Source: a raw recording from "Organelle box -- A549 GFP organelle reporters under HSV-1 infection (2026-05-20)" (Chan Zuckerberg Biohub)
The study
The archive films live A549 human lung adenocarcinoma cells, each well carrying one GFP-tagged organelle marker, either uninfected or given mCherry-tagged herpes simplex virus 1 (HSV-1) at MOI 3.

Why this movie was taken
It is one of 16 infected fields with the RAB11A marker; 9 uninfected fields from well D5 are the control. Nobody chose it for what it shows, and it may be uneventful. Top left: GFP-RAB11A, marking recycling endosomes, a maximum projection that may not span the cells' whole depth. Top right: label-free phase reconstructed from brightfield, one plane. Bottom left: the virus's mCherry, which fills infected cells, one plane. Bottom right: Hoechst (DNA), one plane. Spinning-disk confocal, 0.349 µm per pixel. Seven frames, at 0, 3, 6, 9, 12, 15 and 18 h after virus was added; later frames had no cells in focus and were cut. Cells can move, divide or detach unseen between frames. Fluorescence is shown at fixed contrast with gamma 0.7, and the brightest parts can saturate. Bleaching, drift and focus are not corrected. Fields of one well may overlap and are not independent replicates.

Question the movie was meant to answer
Do the RAB11A signal, cell shape, nuclear DNA stain and viral mCherry change over 18 h after virus is added, and if so when and in which cells?

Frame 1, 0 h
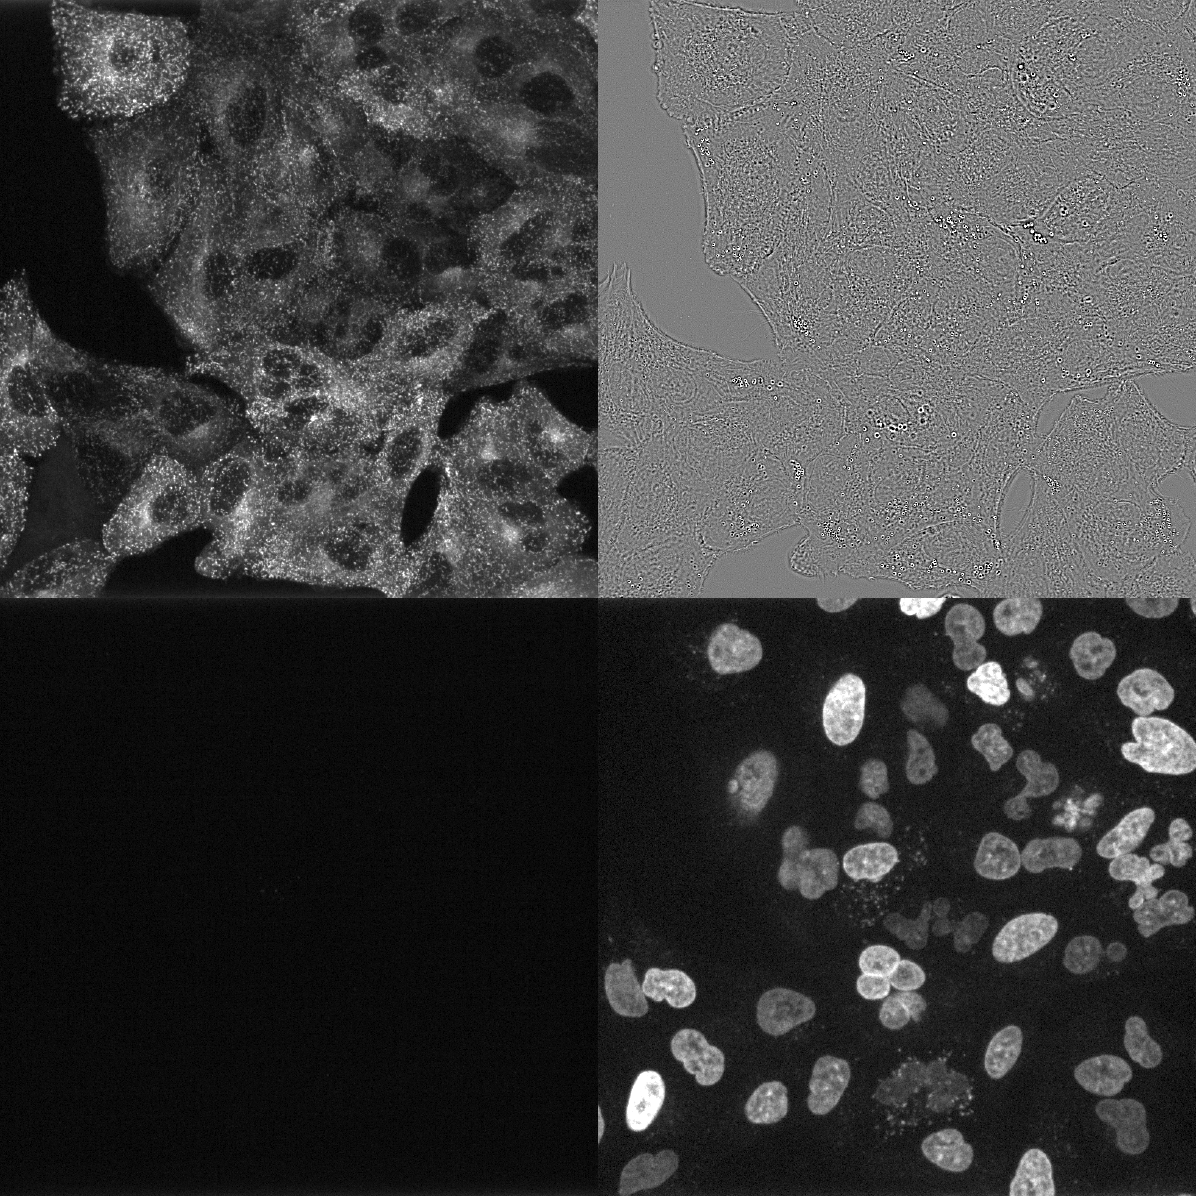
These A549 cells form a flat epithelial sheet whose recycling endosomes return internalised receptors and membrane to the cell surface, with RAB11A directing the carriers. HSV-1 will test this system: in other work, capsids dock at nuclear pores, viral genes and DNA are expressed and copied in the nucleus, and new capsids gain their final envelope on cytoplasmic membranes. Knockdown studies implicate endocytic tubules, with a role for RAB11, in that last step.

At 0 h the cells look uninfected. No cell shows mCherry above background, as expected before viral genes have had time to produce the reporter. The cells are well spread and attached, with smooth free edges around the gaps. GFP-RAB11A lies in fine puncta throughout the cytoplasm and is largely excluded from nuclei; some cells also gather it beside the nucleus, probably at the pericentrosomal recycling compartment. Its level differs greatly between neighbours, so each cell is best compared with itself.

The nuclei are already abnormal. Many are oval with textured chromatin, but others are lobed, clustered or split into several bodies, and a few cells carry Hoechst-positive specks around the nucleus. Faulty division, earlier death or engulfed debris could explain these. Since they precede any plausible viral effect, nuclear fragmentation alone cannot later be taken as infection.

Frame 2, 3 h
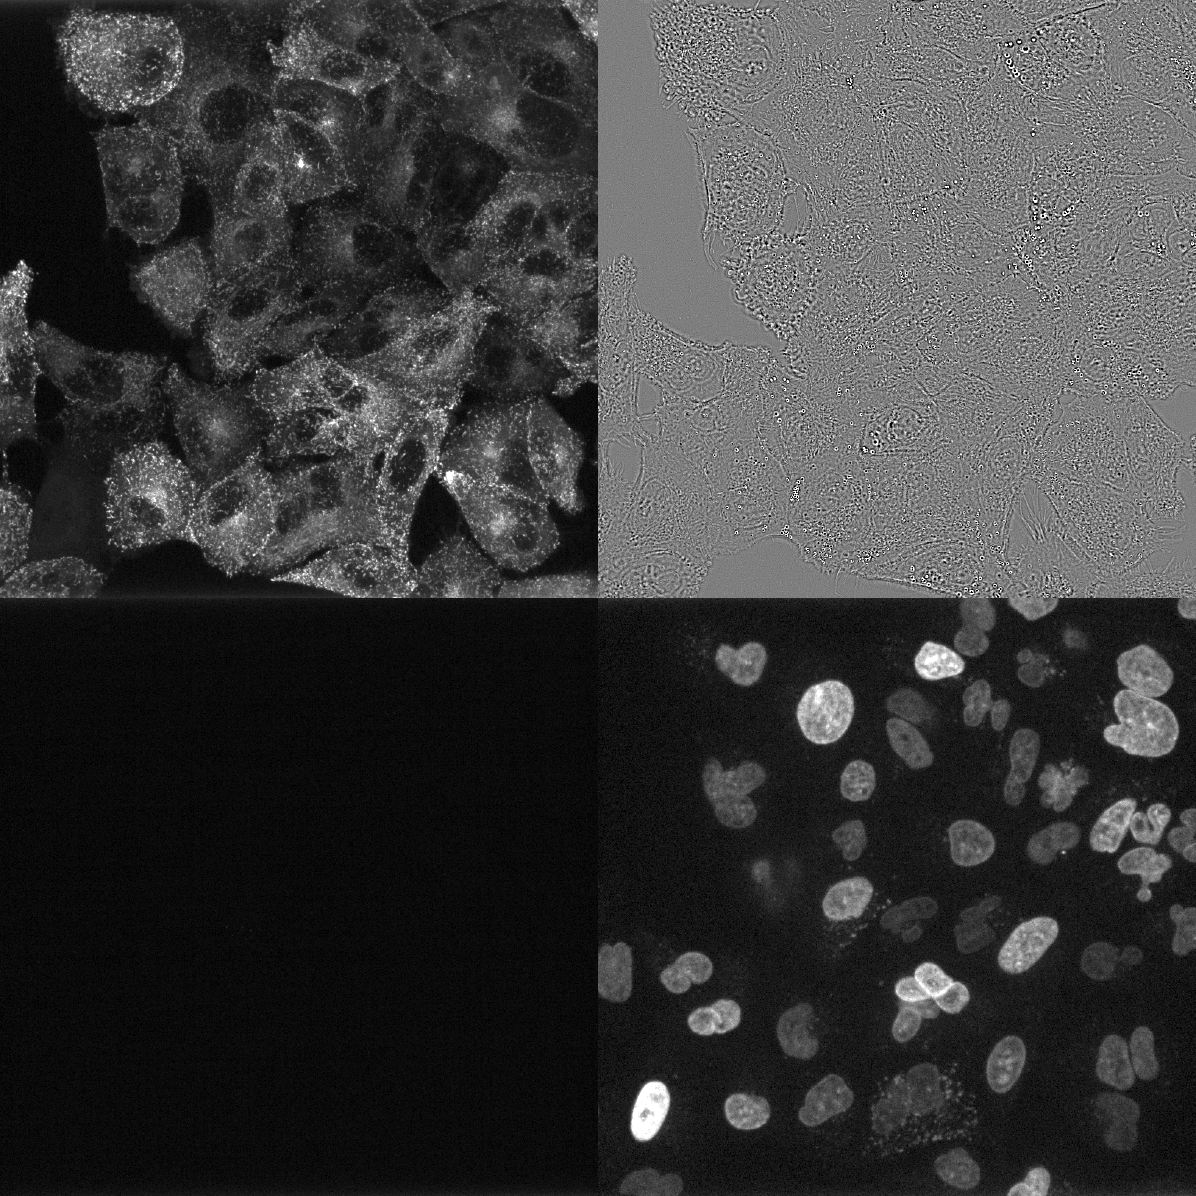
Three hours after virus addition, the cells show no mCherry above background. This does not rule out entry or early viral transcription, because the reporter must first be made and mature.

The sheet is nevertheless remodelling. Several cells at its free edge have become more compact, one edge nucleus now lies largely out of focus, probably lifted as its cell thickened, and small gaps have opened between neighbours. Fine fibres at one gap suggest that a cell margin retracted. Many cells now show RAB11A outlining their borders as well as in puncta, and one has a new intense juxtanuclear focus. Recycling carriers have probably shifted toward the cortex, although thicker, steeper margins would also strengthen the outline in projection. Uninfected fields do the opposite over these three hours: their cells spread into gaps and RAB11A stays mainly in scattered puncta. Ordinary motility is therefore a poor explanation; early infection is favoured, though a difference between the two wells is not excluded.

Most nuclei keep their form, but one large oval has rounded, and a tightly clumped one now has smoother, broader lobes. Several are dimmer; uninfected nuclei dim too, so bleaching or focus is likelier than DNA loss.

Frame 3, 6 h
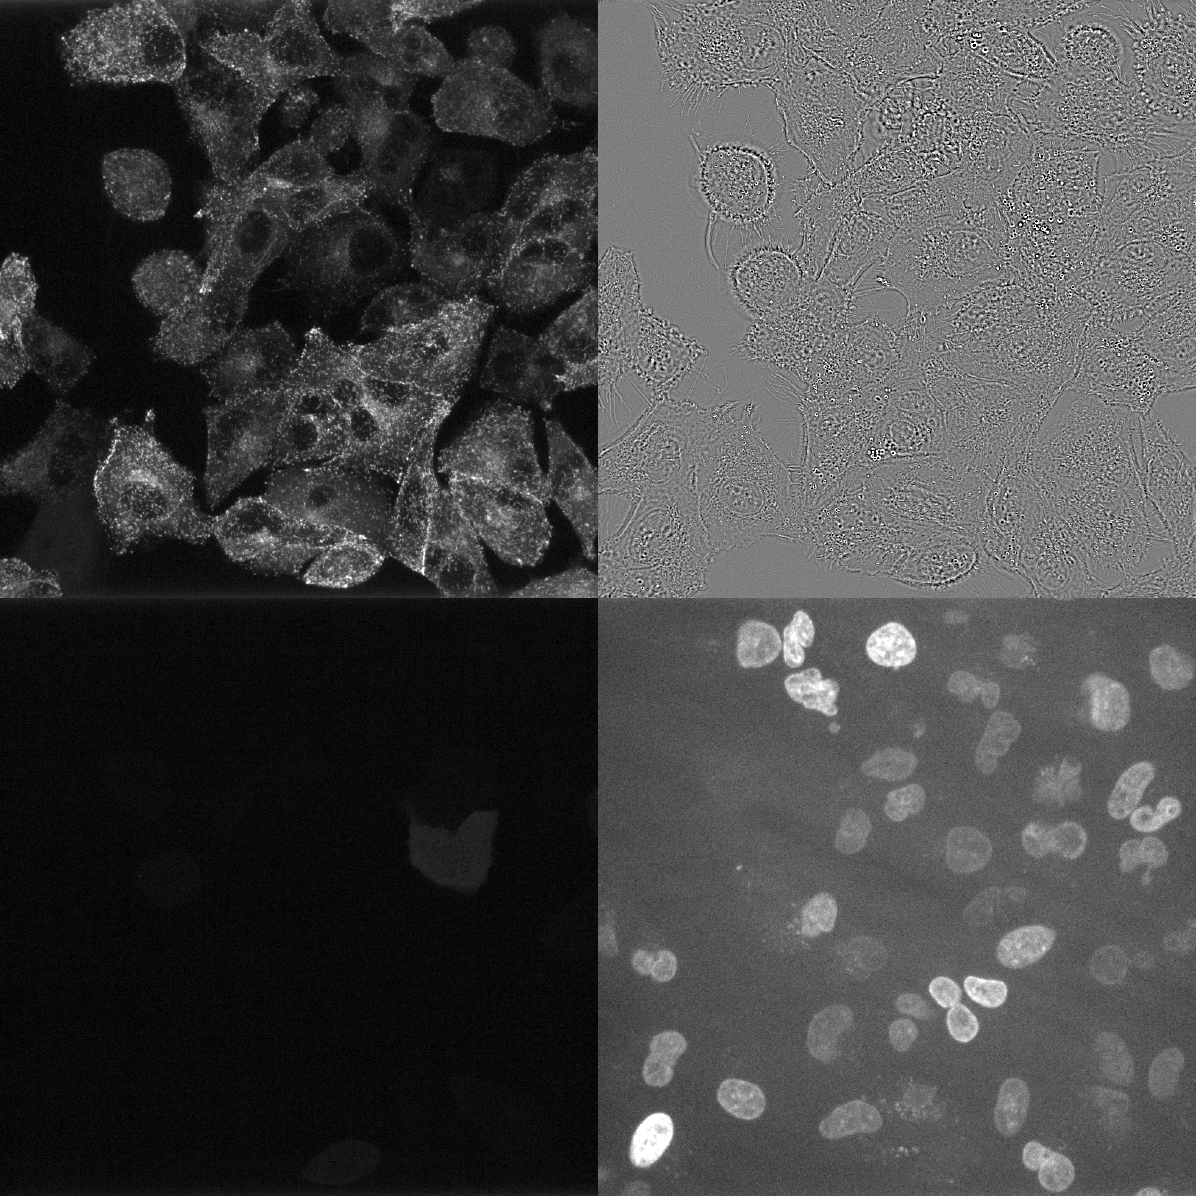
Viral gene expression has become detectable, but unevenly. One spread cell within the sheet is clearly mCherry-positive, a compact cell at the lower gap has about 40% of its level, and about half a dozen others, including both rounded edge cells, carry only traces. Differences in viral dose, timing of entry or host-cell state could explain this spread, and dark cells may still be infected.

The clearly positive cell remains flat, with its RAB11A still mostly punctate. Its nucleus, already elongated and waisted before the reporter appeared, is now more sharply two-lobed, with a brighter Hoechst rim around a paler interior. Viral replication compartments displacing host chromatin could produce the rim, whereas the lobing itself predates detectable expression.

Two edge cells have rounded, leaving retraction fibres, and their nuclei have left the focal plane. Both have much less mCherry than the flat positive cell, so rounding does not simply follow reporter level. Gaps have widened, while uninfected sheets keep their cover or gain it, and many cells keep RAB11A along their borders. Hoechst background rose even outside cells, a haze confined to this field, so reduced nuclear contrast is not evidence of DNA loss.

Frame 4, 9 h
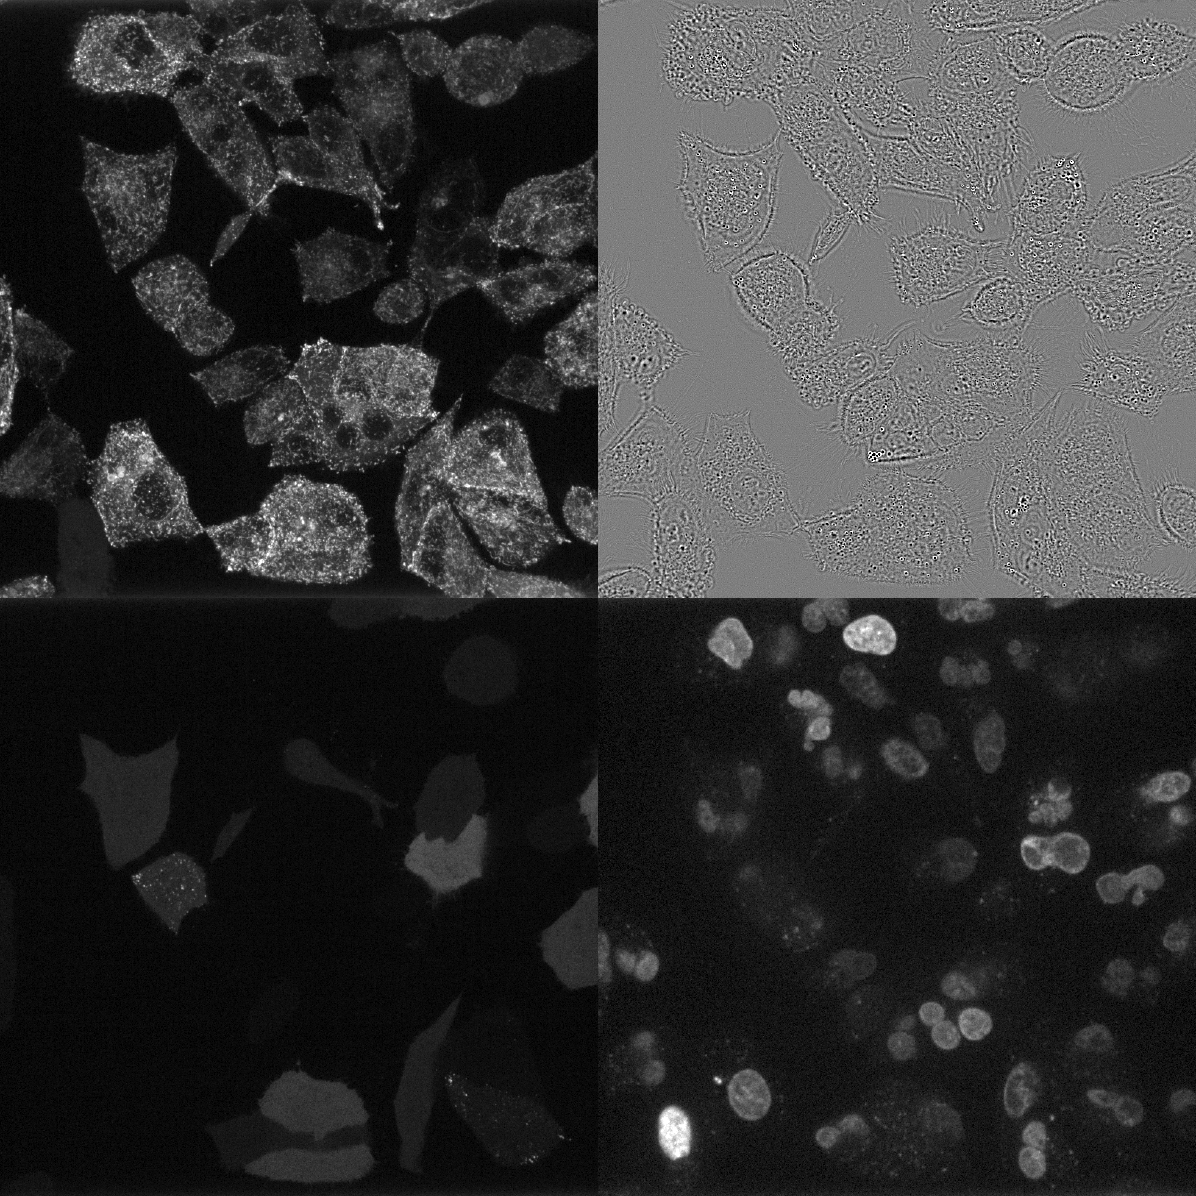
Viral gene expression has spread, with mCherry now in about twenty cells at very different levels, probably because they began infection at different times. Two cells carry mCherry in bright specks, possibly lysosomal accumulation or engulfed debris.

The sheet has broken into islands as cells contracted and lost contact. Uninfected fields keep spreading over the same hours, so infection is the likeliest cause, perhaps by weakening adhesion and the cytoskeleton. Yet a central group with little or no mCherry also drew together, so undetected infection or neighbours' traction remain possible. The isolated cell rounded at 6 h with only a trace of mCherry appears to have respread and is now clearly positive; if it is the same cell, its rounding was reversible.

Near the lower gap, the compact cell positive at 6 h and the dark cell beside it no longer show separate outlines, and both areas have the same mCherry. Fusion could do this, or the compact cell may have spread over its neighbour.

The first positive cell remains attached, its two-lobed nucleus now sharply rimmed around paler interiors, strengthening the case for displaced chromatin, although lower background also improves contrast. RAB11A stays mostly punctate in positive and negative cells.

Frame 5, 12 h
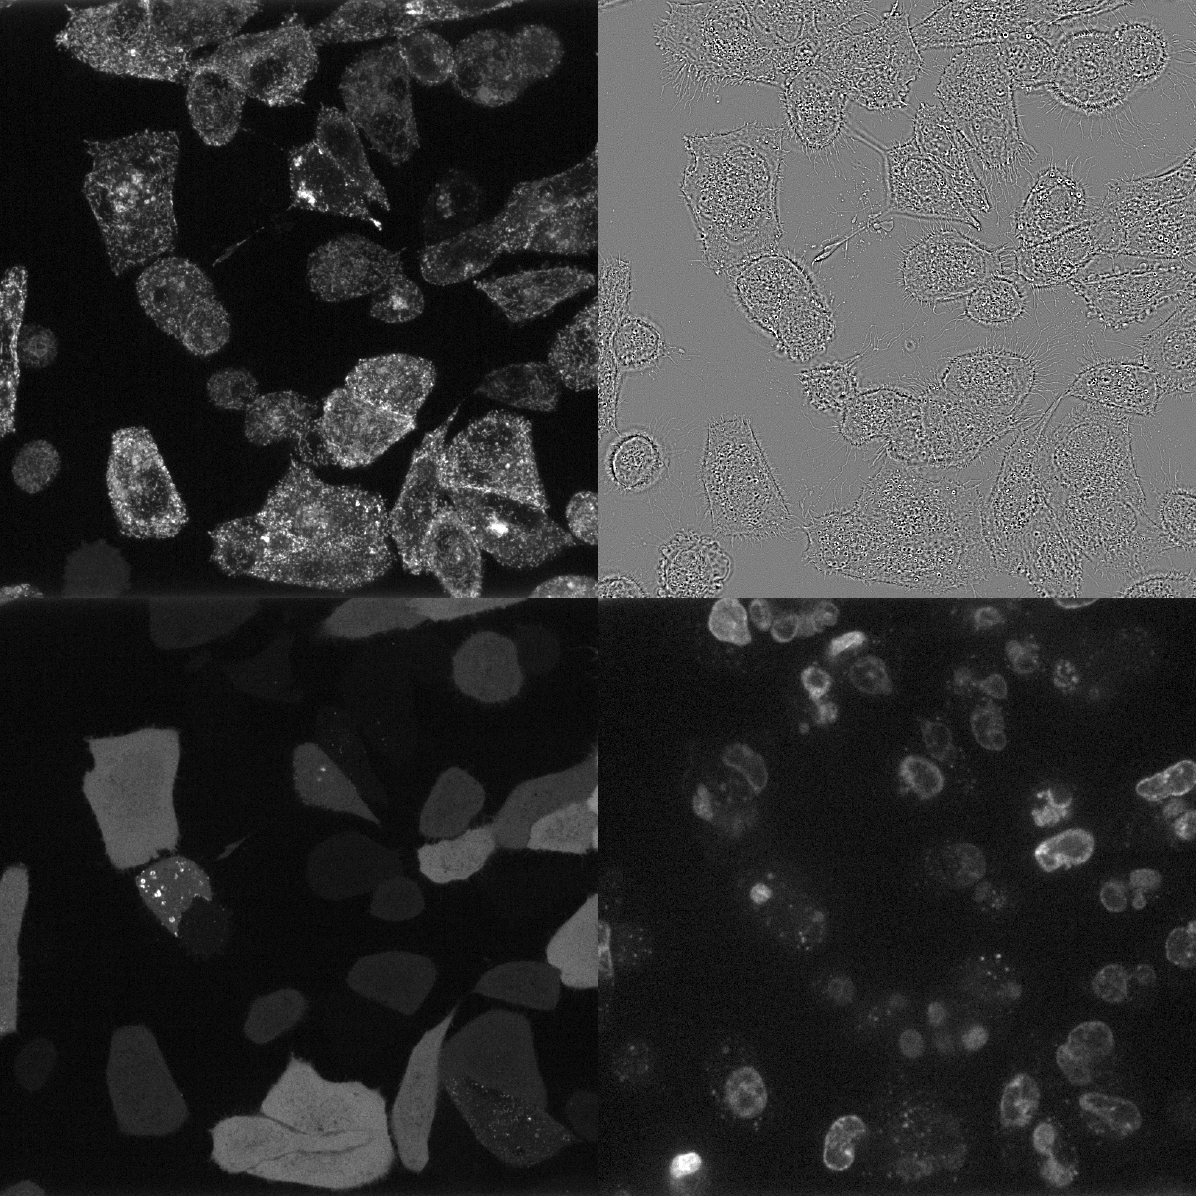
Viral gene expression is still rising in cells already infected and appearing in others; roughly two-thirds of the cell-covered area is now mCherry-positive. Signal more than triples in the large isolated cell. In the lower group, the two formerly separate areas still match in level and now join around the tip of a neighbour's thin extension, so they share one cytoplasm or belong to one cell. That dim neighbour has caught up, but dark seams keep it distinct.

Chromatin now lies against the nuclear rim around pale interiors in many mCherry-positive cells, as expected if replication compartments push it outward (in other cells the two develop together, PMC6832731). An isolated cell with newly visible, weak mCherry shows its formerly textured nucleus turning patchy and rimmed, so this is not restricted to strong expressers.

RAB11A has gathered into coarse bright clusters in several cells: the large isolated strong expresser, a cell in the upper group, a small weak expresser and a dim cell with mCherry specks. Infection may be drawing recycling membranes together near the nucleus, or cell compaction may concentrate them; many cells remain punctate.

Rounding continues. One small cell has compacted while still dark, and another mCherry-negative cell rounded around a smaller, intensely stained nucleus: dying or mitotic.

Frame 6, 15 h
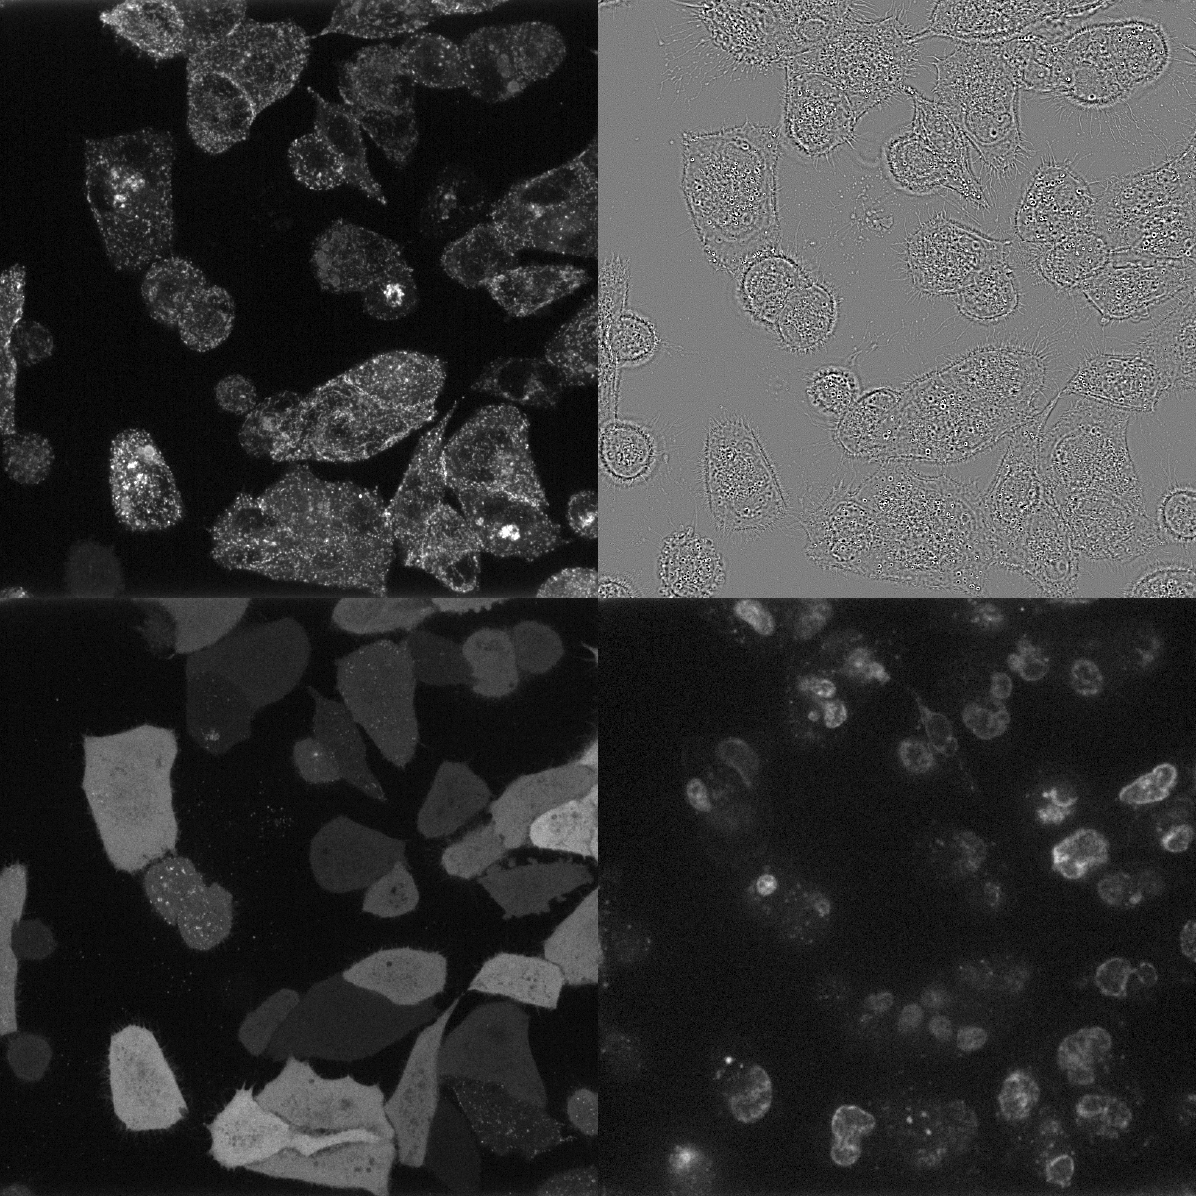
Viral gene expression now reaches nearly all cells. mCherry rises about sevenfold in the isolated lower cell and strongly in several cells that were weak at 12 h, consistent with staggered infections. In the lower group, the neighbour that was dimmest at 9 h now exceeds the joined cell it crosses, so those two have not fused. The speck-bearing cell and its formerly dim neighbour, however, now share similar mCherry and specks; cytoplasmic mixing is possible, but phase still shows two lobes, so catch-up or overlap remains plausible.

RAB11A clusters persist in the large isolated cell and become coarser in the isolated lower cell, both strong expressers. In one small cell the focus that appeared at 12 h has intensified and now coincides with holes in mCherry, suggesting swollen vesicles that exclude cytosol. Virus-altered recycling or assembly membranes could do this, as could stress. Clustering is neither universal nor stable: one positive cell rounded and lost its cluster.

Strong expressers often stay spread, while the small cell that compacted dark at 12 h is now rounder with only a trace of mCherry. Peripheral chromatin persists in many nuclei. The cell with condensed DNA remains single and mCherry-negative, its nucleus now blurred, so death is likelier than division.

